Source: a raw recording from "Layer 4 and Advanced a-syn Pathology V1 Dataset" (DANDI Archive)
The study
Alpha-synuclein preformed fibrils, which seed Lewy-like aggregates, were injected into mouse primary visual cortex (V1). Neuronal calcium was then imaged in vivo, in layer 4 at 3-6 months and in another mouse line at an advanced stage. The files do not say whether this mouse received fibrils or was a control.

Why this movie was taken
It is one of many recordings made to follow V1 activity, here in a visual stimulation run (labelled DG, read as drifting gratings) 4 months after injection. Stimulus times are not stored. Two-photon imaging of a live Scnn1a-Cre:GCaMP8s mouse; GCaMP8s, mainly in layer 4 excitatory neurons, brightens when they fire and does not label aggregates. Left: fluorescence, fixed contrast. Right: dF/F of the same field against each pixel's 30th percentile, black 0% to white +48%; fine speckle is noise and embossed edges are tissue motion. The clip is a 59.6 s excerpt (raw frames 412-1011 of 1500, 10 Hz), 150 frames 0.4 s apart, each averaging 4 raw frames, so faster events are blurred. Frames were rigidly aligned, downsized and smoothed. Scale and orientation are unknown.

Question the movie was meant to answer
Which cells in this field change in calcium signal during the run, when, and are changes isolated or shared?

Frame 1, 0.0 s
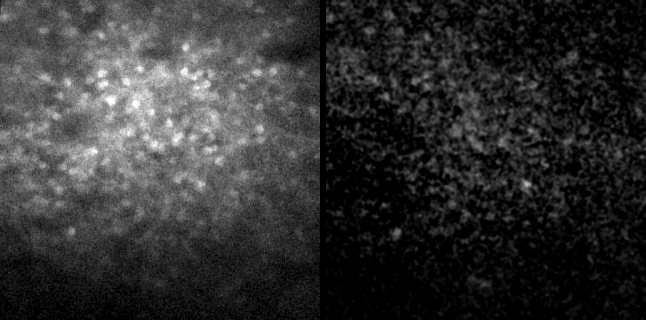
These are excitatory neurons of layer 4 in mouse V1, the main cortical target of visual thalamic input, which they pass on to one another and to the upper layers. When such a cell fires, calcium enters through voltage-gated channels and binds GCaMP8s, so its soma brightens within a fraction of a second and then fades as calcium is cleared. Dendrites and axons, packed between the somata as neuropil, add a diffuse glow that follows the summed activity of many cells. Gratings normally drive subsets of V1 neurons according to orientation and retinotopic position, while arousal and locomotion can shift the whole population. The run asks how much of that activity is individual and how much is shared; fibril-seeded pathology could alter either, but this mouse's treatment is unknown.

At this moment the network is mostly near baseline. Many small somata are visible in fluorescence, yet their brightness also reflects expression and optics, and few stand out in dF/F. Two cells, one below the dense central cluster and one isolated nearer the dim margin, are modestly elevated, so they have probably fired recently. A weak, patchy rise across the central neuropil and somata suggests low-level shared activity, although noise is close to that size.

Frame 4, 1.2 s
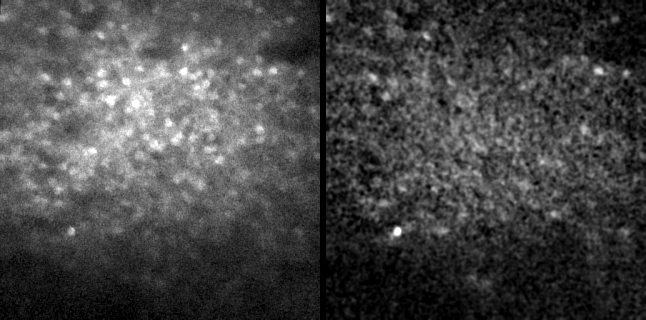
Two kinds of activity now separate: one cell firing on its own, and a rise shared by the population. The isolated neuron near the dim margin brightens at every step from 0 to 1.2 s while its surroundings stay near baseline until the last step. It is therefore probably firing repeatedly, with calcium entering faster than it is cleared. The cell below the central cluster fades within about 0.4-0.8 s, as expected after a brief burst.

Between 0.8 and 1.2 s, neuropil and somata across most of the field rise together, by about 10% in the centre and half that in the dim margin. Several scattered somata exceed this background, including a pair beside the dark, probably vascular, gap; the brighter of these had begun rising by 0.8 s. Such a fast, broad onset, strongest where labelled tissue is densest, would fit common thalamic drive from a grating or a shift in arousal, recruiting some cells more strongly. Without stimulus times these cannot be separated. The cells stay in register through the rise, so tissue movement is not an obvious cause, though a change in light or blood absorption could add to the diffuse part.

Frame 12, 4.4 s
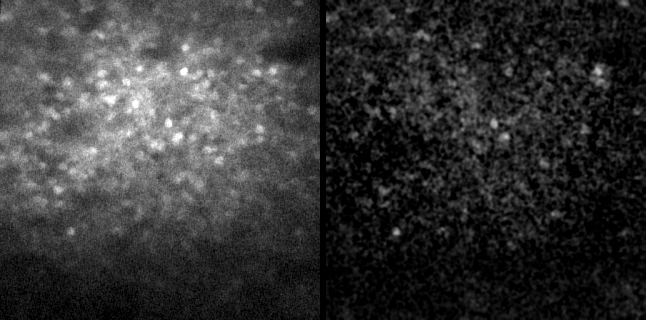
The shared activity has subsided by 4.4 s, while a few neurons remain active on their own schedules. The isolated neuron near the dim margin stays strongly elevated until about 2.8 s, then declines over the next 1.6 s without reaching baseline. GCaMP8s usually fades faster than this after a brief burst, so its firing probably tapered off rather than stopping abruptly.

The cell beside the vascular gap stays elevated over its surroundings throughout, strongest from 2.4 to 3.2 s, then weakens as an adjacent soma becomes visible. Its dip at 1.6 s is mostly the background falling, so one long bout of uneven firing explains it better than separate bouts. Of two neighbouring central neurons, one rises by 2.0 s and stays raised, and the other joins it by 4.0 s. Both still exceed the falling background at 4.4 s, so their signal is not just neuropil. Shared input or similar tuning could link them, but their onsets differ by about 2 s.

The diffuse signal waxes and wanes before dropping sharply from 4.0 s, so it is not one population onset with a simple decay. The cells stay in register as it falls, so movement is not evident, but the fall reaches the dim margin, and light or blood absorption could contribute.

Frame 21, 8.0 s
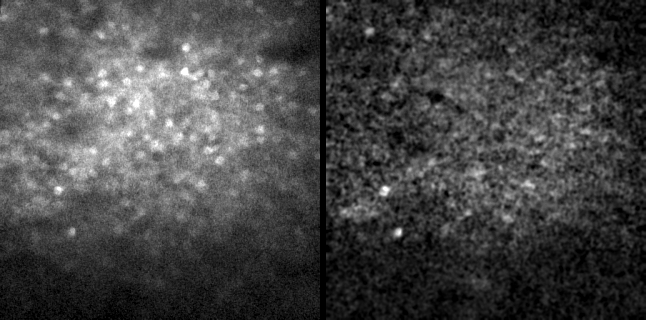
Neurons keep firing on individual schedules, with the isolated cell by the dim margin entering a second bout. That cell is faint at 4.8 s, brightens by 5.6 s and stays strong through 8.0 s, implying repeated spiking rather than one burst, though this bout is weaker than the one that opened the clip. Its low point coincides with a field-wide dip, but it also loses contrast against its own surroundings, so its firing probably did slow then. A shared pause in drive could explain both.

Other cells take turns. One at the upper centre is bright at 6.4 s and weak by 6.8 s, while one on the lower flank is strongest from 6.4 to 6.8 s and lingers weakly to 8.0 s. An oblique streak ending there at 7.2 s is probably a dendrite or axon, either active or shifted into focus. The central pair weakens by 6.4 s.

At 8.0 s two distant neurons stand out, one near the isolated cell, as central neuropil rises about 9%, three times as much as the dim margin. A dark spot in the centre marks a soma that stays at its own baseline while its neighbours brighten. The cells remain in register, so the broad rise is fair, though not decisive, evidence for shared drive.

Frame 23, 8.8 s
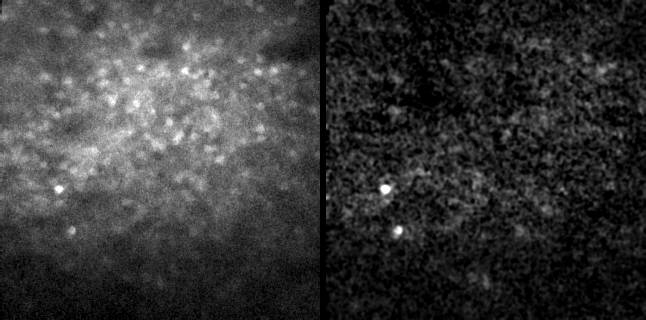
The neuron that joined at 8.0 s near the isolated cell is now firing hard on its own. Its soma climbs at 8.4 and 8.8 s to become the brightest in the field, while the surrounding neuropil falls. Calcium is therefore probably still entering faster than it is cleared, as in sustained spiking. A signal rising against a falling background cannot be neuropil spillover, and a focal shift alone is unlikely to explain it.

The isolated cell stays active, with a slight dip at 8.4 s. The two bouts overlap but began more than 2 s apart, so a single common trigger is unlikely, although similar tuning could still link them. The other recruit at 8.0 s, far across the field, has nearly faded by 8.4 s, consistent with a short burst.

The diffuse rise lasted less than a second, short enough for a brief shared input followed by GCaMP8s decay. A darker central patch at 8.8 s covers somata and neuropil that have dropped below their own baseline. The field moves only slightly and evenly here, by much less than a cell's width, so the patch more likely reflects low local activity than displaced tissue.

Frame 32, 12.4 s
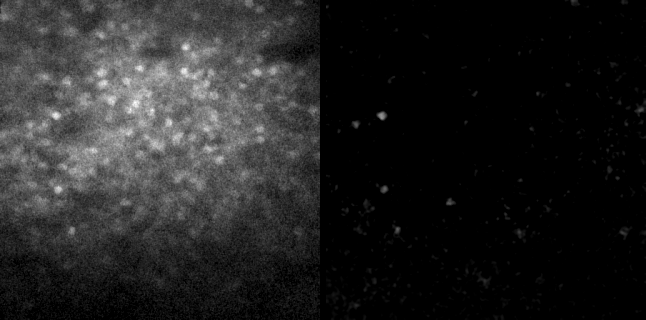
Activity passes from the two long-firing neurons to others, with few signs of a single common onset. The neuron that joined at 8.0 s dims from 9.6 to 10.4 s even as surrounding neuropil brightens, so its firing is probably slowing; the isolated cell fades later, from 11.2 s. An upper-centre neuron is active from 9.6 s and fading by 12.0 s. On the lower flank, one cell stands out at 10.0 s and another climbs from 10.4 to a peak at 10.8-11.2 s. Two neighbouring somata beside the dark patch on the isolated cell's side then rise together between 11.2 and 11.6 s. The one nearer the centre keeps climbing to 12.0 s while its partner weakens, so they may share a trigger but not its duration.

Neuropil swells around 9.2-9.6 and 10.4 s, possibly from shared drive, then falls to or below baseline by 12.4 s. The centre loses about 15% from 11.2 s and the dim margin slightly less, while the cells stay in register. Movement is therefore not the obvious cause; waning shared input is plausible, but light level or blood absorption could contribute, and the survivors show that the network is not silent.

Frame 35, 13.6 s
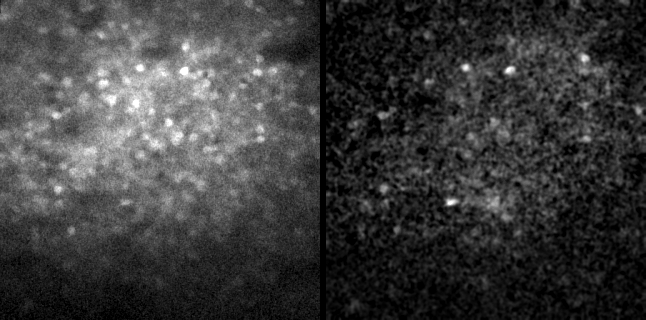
Several widely separated neurons fire almost together, the clearest candidate so far for shared recruitment. Through 12.8 s most of the field stays at or below baseline. By 13.2 s neuropil rises across the centre and the side away from the dark patch, and by 13.6 s more broadly. In that last 0.4 s step three somata along the upper part of the field and one below the central cluster jump well above their surroundings, each by about 20-30 percentage points. The lower one had been weakly active at 12.4 s, so it strengthens again rather than starting from rest.

Rising neuropil followed by selective somatic firing would fit a common input, such as a grating or arousal, driving only the best-matched cells past threshold. A light or blood-absorption change could add to the diffuse recovery, but cannot easily produce such strong, selective somatic jumps.

The neuron beside the dark patch behaves differently: it stays active through 13.2 s, then dims as its surroundings brighten, so its own firing has probably slowed.

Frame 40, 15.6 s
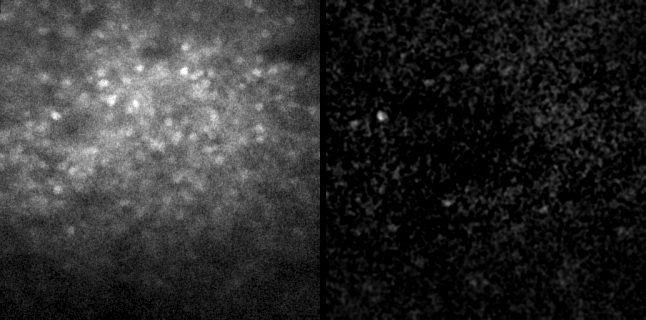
The neurons recruited together by 13.6 s drop out one by one, so their shared onset is not followed by a shared offset. Of the upper three, the one nearest the dark patch is already weaker by 14.0 s and flickers faintly thereafter. The farthest fades at 14.4 s and is lost by 14.8 s, while the middle one peaks near 14.0 s and declines through 15.2 s. The cell below the central cluster stays strong until 14.8 s, then falls to a trace by 15.6 s. Because GCaMP8s usually decays within a second, the last two probably kept spiking after the common onset. Common input could have started the group, with tuning, recurrent drive or adaptation setting how long each fired.

The neuron beside the dark patch re-engages on its own, brightening at 14.8 s, dipping, then standing out at 15.6 s. By then central neuropil has collapsed while the side away from the patch holds up, suggesting reduced local activity or a tilted focus shift rather than uniform dimming.

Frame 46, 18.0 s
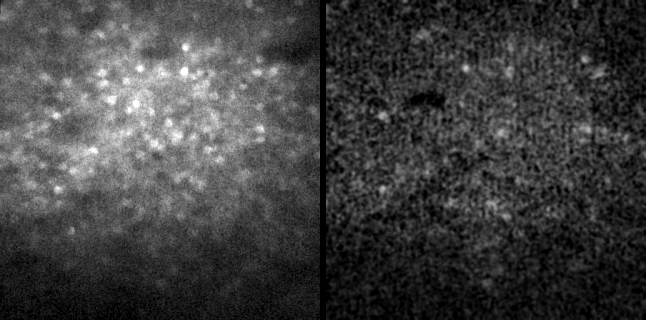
The neuron beside the dark patch keeps firing through a field-wide low and through the broad rise that follows. Its soma stays about 20% above baseline from 15.6 to 17.6 s and reaches about 30% at 18.0 s, far longer than one brief burst would last, so it probably spiked repeatedly. It looks less conspicuous at 18.0 s because its surroundings brighten, not because it dims. The cell below the central cluster also holds its signal to 18.0 s, so its activity did not end with the fall at 15.6 s. The neuron that fired beside the isolated cell at 8.0 s, still faint at 16.4 s, stands out again at 17.6 s.

Neuropil recovers at 17.6 s and rises widely by 18.0 s, when several scattered somata exceed it modestly. The low at about 16.4 s follows the one at 12.4 s by 4 s, and both were followed by a broad rise with somatic recruitment, so a repeating shared input is possible. A dark spot in the centre covers neighbouring somata that remain at their own baseline. The tissue does not move measurably, so movement is a poor explanation for the rise.

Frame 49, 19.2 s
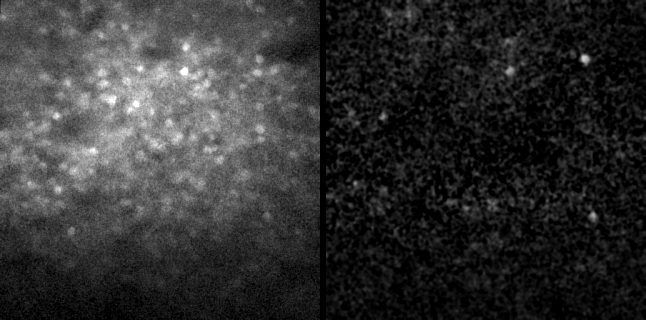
Three separated neurons outlast the broad rise, so it gives way to selective firing rather than population-wide activity. At 18.4 s an upper-centre neuron jumps well above its neuropil, then weakens through 19.2 s, consistent with a burst followed by slower firing. One of the pair beside the vascular gap strengthens from 18.0 s and holds at 19.2 s, probably through repeated spiking, while its partner fades. A third cell, on that same side but near the dim margin, is raised at 18.4 s and clearest at 19.2 s. Their overlapping but differently shaped bouts could reflect shared input filtered by each cell's tuning, or simply coincidence.

Two central somata that were raised at 18.0 s fade by 18.8 s, and neuropil falls steeply by 19.2 s. The cells stay in register throughout, so the fall is not readily put down to movement; the end of a shared input would fit it, though light or blood absorption could contribute. The three firing cells show that the network did not fall silent.

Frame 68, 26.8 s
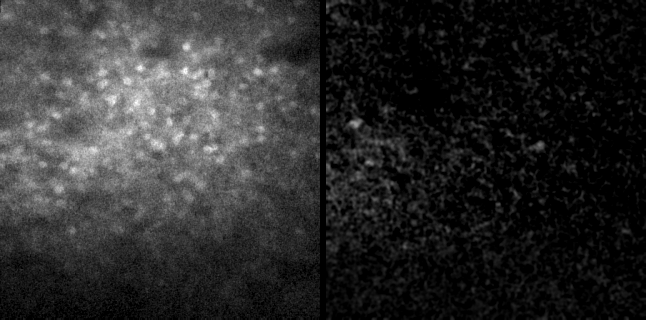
Firing passes from the neuron beside the vascular gap to the isolated cell near the dim margin, on the opposite flank, before a deep field-wide low. The gap cell still stands out at 20.4 s, though nearly everything else falls below baseline, and remains strong at 21.6 s. An upper-centre neuron is bright again by then as neuropil rises. The isolated cell, in the position of the early long-firing one, is now among the brightest. At 23.2 s it remains clearly active while the gap cell has faded, so it probably kept spiking or fired again after any shared input had passed.

By 24.4 s the whole field drops well below baseline, yet somata remain distinct and in register. One soma on the isolated cell's flank stays above its dimmed surroundings, so the network is not silent. This is the fourth low at about 4 s intervals (12.4, 16.4, 20.4 and 24.4 s), a regularity expected of repeated stimulus presentations, and grating-driven neuropil is strongly modulated in V1 layer 2/3 (PMC5519560). Its unusual depth, similar at the centre and upper edge, suggests that light level or blood absorption adds to it. Recovery by 26.8 s is uneven, strongest on the isolated cell's flank, where that same soma and another toward the centre rise modestly.

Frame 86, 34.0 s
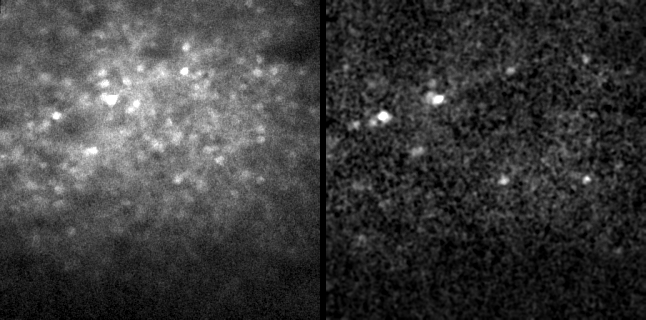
Two neighbouring neurons on the isolated cell's flank begin strong firing while most of the field sits near or below baseline, so their activity needs no population-wide rise. They occupy the positions of the pair active beside the dark patch at 11.6-12.4 s. One was already modestly raised at 26.8 s; both are clear at 27.2 s and bright by 27.6-28.0 s. The cell nearer the centre stays strong through 34.0 s, far longer than one burst, implying repeated spiking. Its partner weakens after 32.0 s, just as a soma between them becomes visible. Similar tuning or recurrent excitation could link them, but this movie cannot show a connection.

Recruitment widens at 31.6 s, when several scattered central and upper somata exceed a broad rise. One central cell, active from about 31.2 s, outlasts the background drop at 32.8 s and strengthens sharply by 34.0 s, when a touching neighbour and two separated lower neurons join it. Shared drive could recruit them: the swell at 31.6 s is about three times larger in the centre than in the dim margin, and the cells stay in register. Light or absorption changes may still add to the swings.

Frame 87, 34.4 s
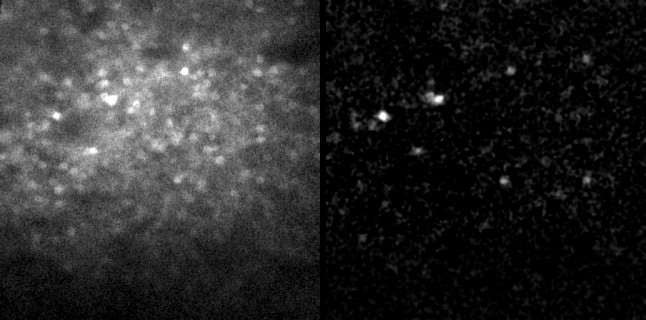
The same scattered neurons stay active while the diffuse signal around them collapses within 0.4 s, so their calcium signals are mostly their own rather than neuropil spillover. The long-firing cell on the isolated cell's flank and the central cell that had jumped by 34.0 s both remain strong, and a dimmer soma touching the central cell persists too. An upper-centre neuron and the two separated lower neurons dim, but by roughly as much as their surroundings, so this does not show that they stopped firing; 0.4 s is also short enough for residual calcium to remain after a burst.

The fall of about 8% is similar in the centre and the dim margin, so a change in light or blood absorption may contribute. The cells themselves do not shift, which argues against movement, and a drop this fast is also within reach of GCaMP8s decay once a brief shared input ends. The overlapping somatic activity still leaves shared recruitment possible.

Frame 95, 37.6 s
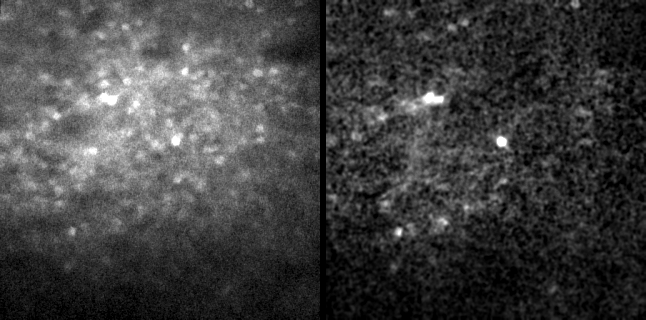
Firing begins to pass from the long-firing neuron to a new set of cells, two of which start before the broad rise. The long-firing neuron stays strong through 36.8 s, then loses about a third of its signal by 37.6 s even as its surroundings brighten, so its spiking has probably slowed after some 9 s. A central neuron, faint at 36.4 s, is among the brightest by 36.8 s. The isolated neuron near the dim margin, quiet since the deep low at 24.4 s, also stands out by 37.2 s. Both remain active at 37.6 s, suggesting abrupt onsets followed by continued firing.

The central cell active since about 31 s weakens by 36.0 s without going silent, then recovers with its touching neighbour, both very strong by 37.6 s. Their joint strengthening makes shared input or similar tuning more plausible. A faint oblique streak between this pair and the long-firing neuron could be an active process or a focal shift, not proof of a connection.

Neuropil rises broadly only at 37.6 s, about twice as much in the centre as in the dim margin, as shared drive would predict, though light could contribute.

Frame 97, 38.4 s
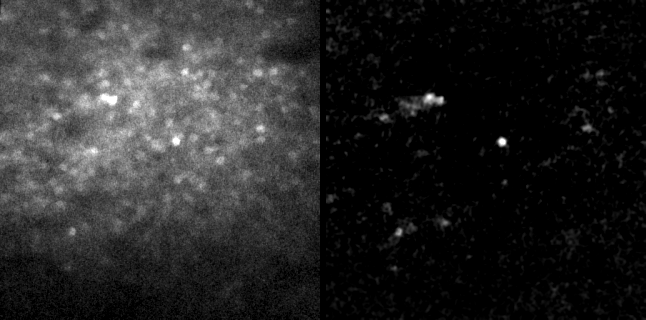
The touching central pair and the separate central neuron stay active as the diffuse signal collapses, so the broad rise at 37.6 s ends without taking these cells with it. Both somata of the pair remain strong at 38.0 s and are only moderately weaker at 38.4 s, while the separate neuron still stands out sharply. Continued spiking probably helps sustain them, although 0.8 s is short enough for residual calcium to contribute. The isolated neuron near the dim margin weakens by 38.0 s but persists.

The signal beside the pair, which I called a streak, now looks more like a diffuse patch. It outlasts the surrounding neuropil, so it may be active local dendrites and axons or out-of-focus somata, with scattered light from the pair possibly adding to it.

Faint upper somata disappear by 38.0 s, as one on the vascular gap's side emerges weakly. Most of the field, including the dim margin, falls below baseline by 38.4 s, by about 14% in the centre and 9% in the margin. The cells stay in register, so waning shared drive or an absorption change fits better than movement, and the surviving cells rule out network silencing.

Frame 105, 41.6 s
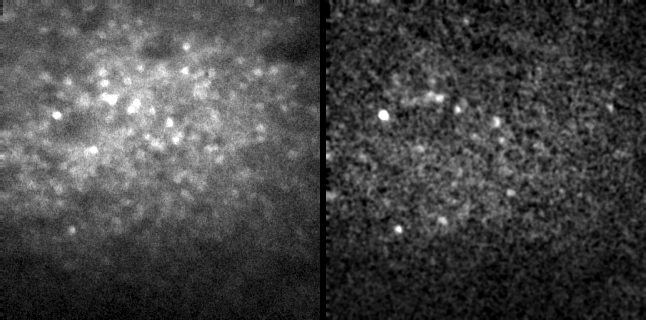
The long-firing neuron beside the touching pair fires again while last interval's active cells wind down. Measured against its surroundings, the separate central neuron loses half its signal between 38.4 and 39.6 s and most of it by 40.4 s. The touching pair fades over a similar time. That is slower than GCaMP8s usually clears after one brief burst, so firing in all three probably tapered off.

At 40.8 s several of these cells start again within one 0.4 s step, as the diffuse signal rises about 6% in the centre. The long-firing neuron, which had kept a weak signal, jumps to roughly three times its level. The isolated neuron near the dim margin doubles, and the central neuron and the touching pair recover in part. This is a good candidate for a shared trigger. By 41.2 s the diffuse signal has fallen back, yet the long-firing neuron is the brightest in the field and the isolated cell remains strong, so their signals are their own.

A second, larger rise at 41.6 s, about 12% in the centre and half that in the margin, brings the pair and several scattered central and lower somata further up. Repeated shared input could recruit them, though light may contribute.

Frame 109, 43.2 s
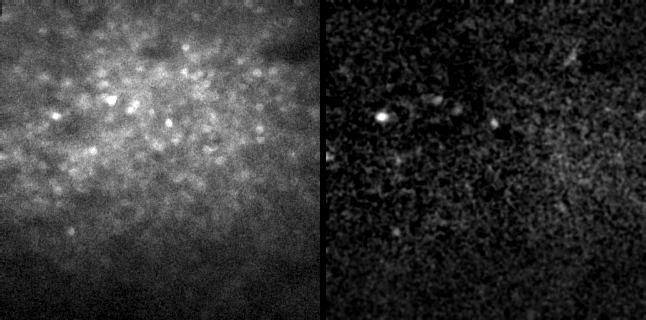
The long-firing neuron keeps spiking while a central neuron fires a shorter bout. The central cell, clearly raised at 41.6 s, rivals the long-firing cell by 42.0 s. It stays near its peak through 42.8 s even as its surroundings lose half their rise, then falls by about a third at 43.2 s. That plateau implies spiking for about a second before calcium began to clear. A dark spot beside it at 43.2 s does not come with any measurable shift of the cells. The long-firing cell remains strong throughout, so its renewed bout has lasted more than 2 s, too long for one brief burst.

Somata lying between these two cells stay active through 42.4 s, then fade with the background, and the isolated cell near the dim margin declines too. Their overlapping activity could reflect shared drive, but unequal durations point to cell-specific firing.

By 43.2 s the background has fallen to near baseline, less so on the side away from the long-firing cell. With several cells still firing, this uneven fall fits a waning shared input better than network silencing.

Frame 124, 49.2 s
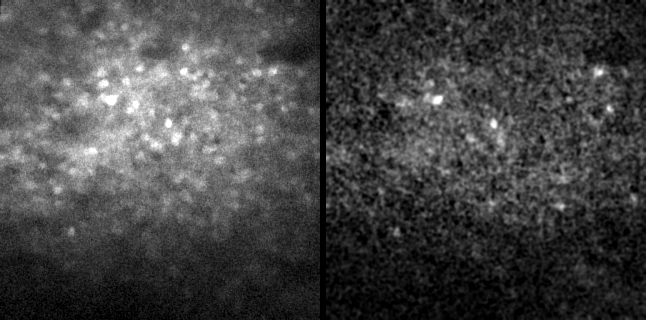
The long-firing neuron finally winds down, and activity passes to other cells in staggered bouts. It is still strong at 44.8 s, clearly weaker at 45.6 s and only faint by 46.4 s even though neuropil has recovered, so its spiking has probably stopped. A lower-flank cell jumps by 43.6 s against a sharply falling background, dims at 45.6 s, then recovers by 46.0 s. The isolated neuron near the dim margin stands out from 46.0 to 47.2 s, with another soma between it and the centre joining at 47.2 s.

The dominant soma of the touching pair brightens by 46.4 s and is the clearest survivor of a field-wide low at 48.0-48.4 s. By 48.8-49.2 s it is strong again as its partner, the central neuron that fired at 42 s, and two somata on the vascular gap's side light up with a large neuropil rise. That rise from 48.4 s is about 30% in the centre and half that in the dim margin. Shared input could recruit this set. The field also shifts slightly during the swing, so focus or light may add to the diffuse part, but cannot easily select these somata.

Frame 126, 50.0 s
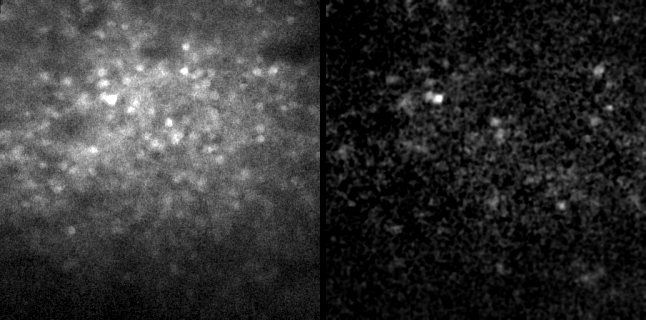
The set of neurons that lit up together by 49.2 s now separates by how firmly each holds its signal. The brighter soma of the touching pair stays near its peak through 50.0 s while the surrounding neuropil falls away, so it is probably still spiking; its weaker partner also holds steady beside it. The central neuron dims over the two steps, as do a soma just below it and the brighter cell on the vascular gap's side, but they lose little contrast against their own surroundings. Their decline therefore says more about the shared background than about an abrupt end to firing. The lower-flank cell stays visible too.

These differences still allow a shared trigger, with each cell's tuning or recurrent input setting how long it responds. The diffuse signal drops in two steps to near baseline, by about 8% in the centre and much less in the dim margin, where the isolated cell fades to a trace. A fall concentrated in densely labelled tissue fits the end of a shared neuropil response better than a uniform loss of light.

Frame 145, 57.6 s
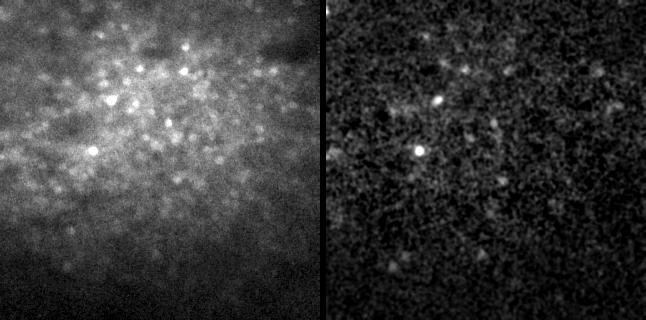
The brighter soma of the touching pair keeps firing while different neighbours join it. It weakens slightly around 50.8 s but remains strong, so it has been active for almost 9 s, probably through repeated spiking. Its partner nearly drops out by 52.4 s, then returns to a second peak at 54.4 s. A third soma just beside them is strong from 51.2 to 54.4 s and gone by 56.4 s. Such overlapping but unequal bouts suggest shared local input or similar tuning, with each cell setting its own duration.

The widest recruitment of this interval comes at 53.6-54.0 s. As neuropil rises, a chain of separated somata from the centre through the lower field to the dim margin lights up within about 0.4-0.8 s, and the partner cell returns with them. This is a strong candidate for a shared trigger. The somata nearer the centre fade within about 1.5 s, while the one in the dim margin lingers past 56 s.

A separate neuron between this group and the dim margin, not raised at 55.2 s, appears at 56.0 s and is the brightest in the field from 56.4 to 57.6 s. Most of the field was near or below baseline when it began, so it needed no population-wide rise. Neuropil rises broadly again by 57.2 s, with weak scattered somata.

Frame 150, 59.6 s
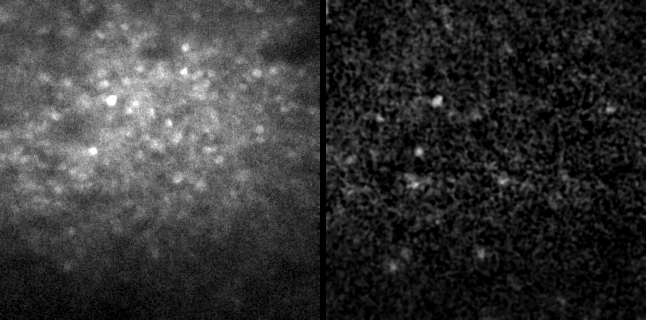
Active neurons wind down at different rates as the clip ends. The separate neuron that dominated at 57.6 s stays high to 58.0 s and then dims unevenly, but still holds more than half its signal at 59.6 s. That decline is slower than GCaMP8s usually clears after a brief burst, so its spiking probably tapered off. The soma at the touching pair weakens less and is now about level with it. A neuron below the central cluster, one of those recruited at 54.0 s and raised again since 56.8 s, peaks at 58.0 s as the background falls, then declines to a moderate signal, consistent with renewed firing of its own. Another soma beside the separate neuron emerges by 59.2 s, but spreads into a smear at 59.6 s, so focus may contribute there.

The diffuse signal drops, partly recovers and dips again within 2 s while the cells stay in register, so movement is not the obvious cause. Across the excerpt, individual neurons fire selective, staggered bouts on top of field-wide swells that return about every 4 s. Most clustered onsets fall on those swells, which suggests a paced, shared input, but without stimulus times its cause stays open.

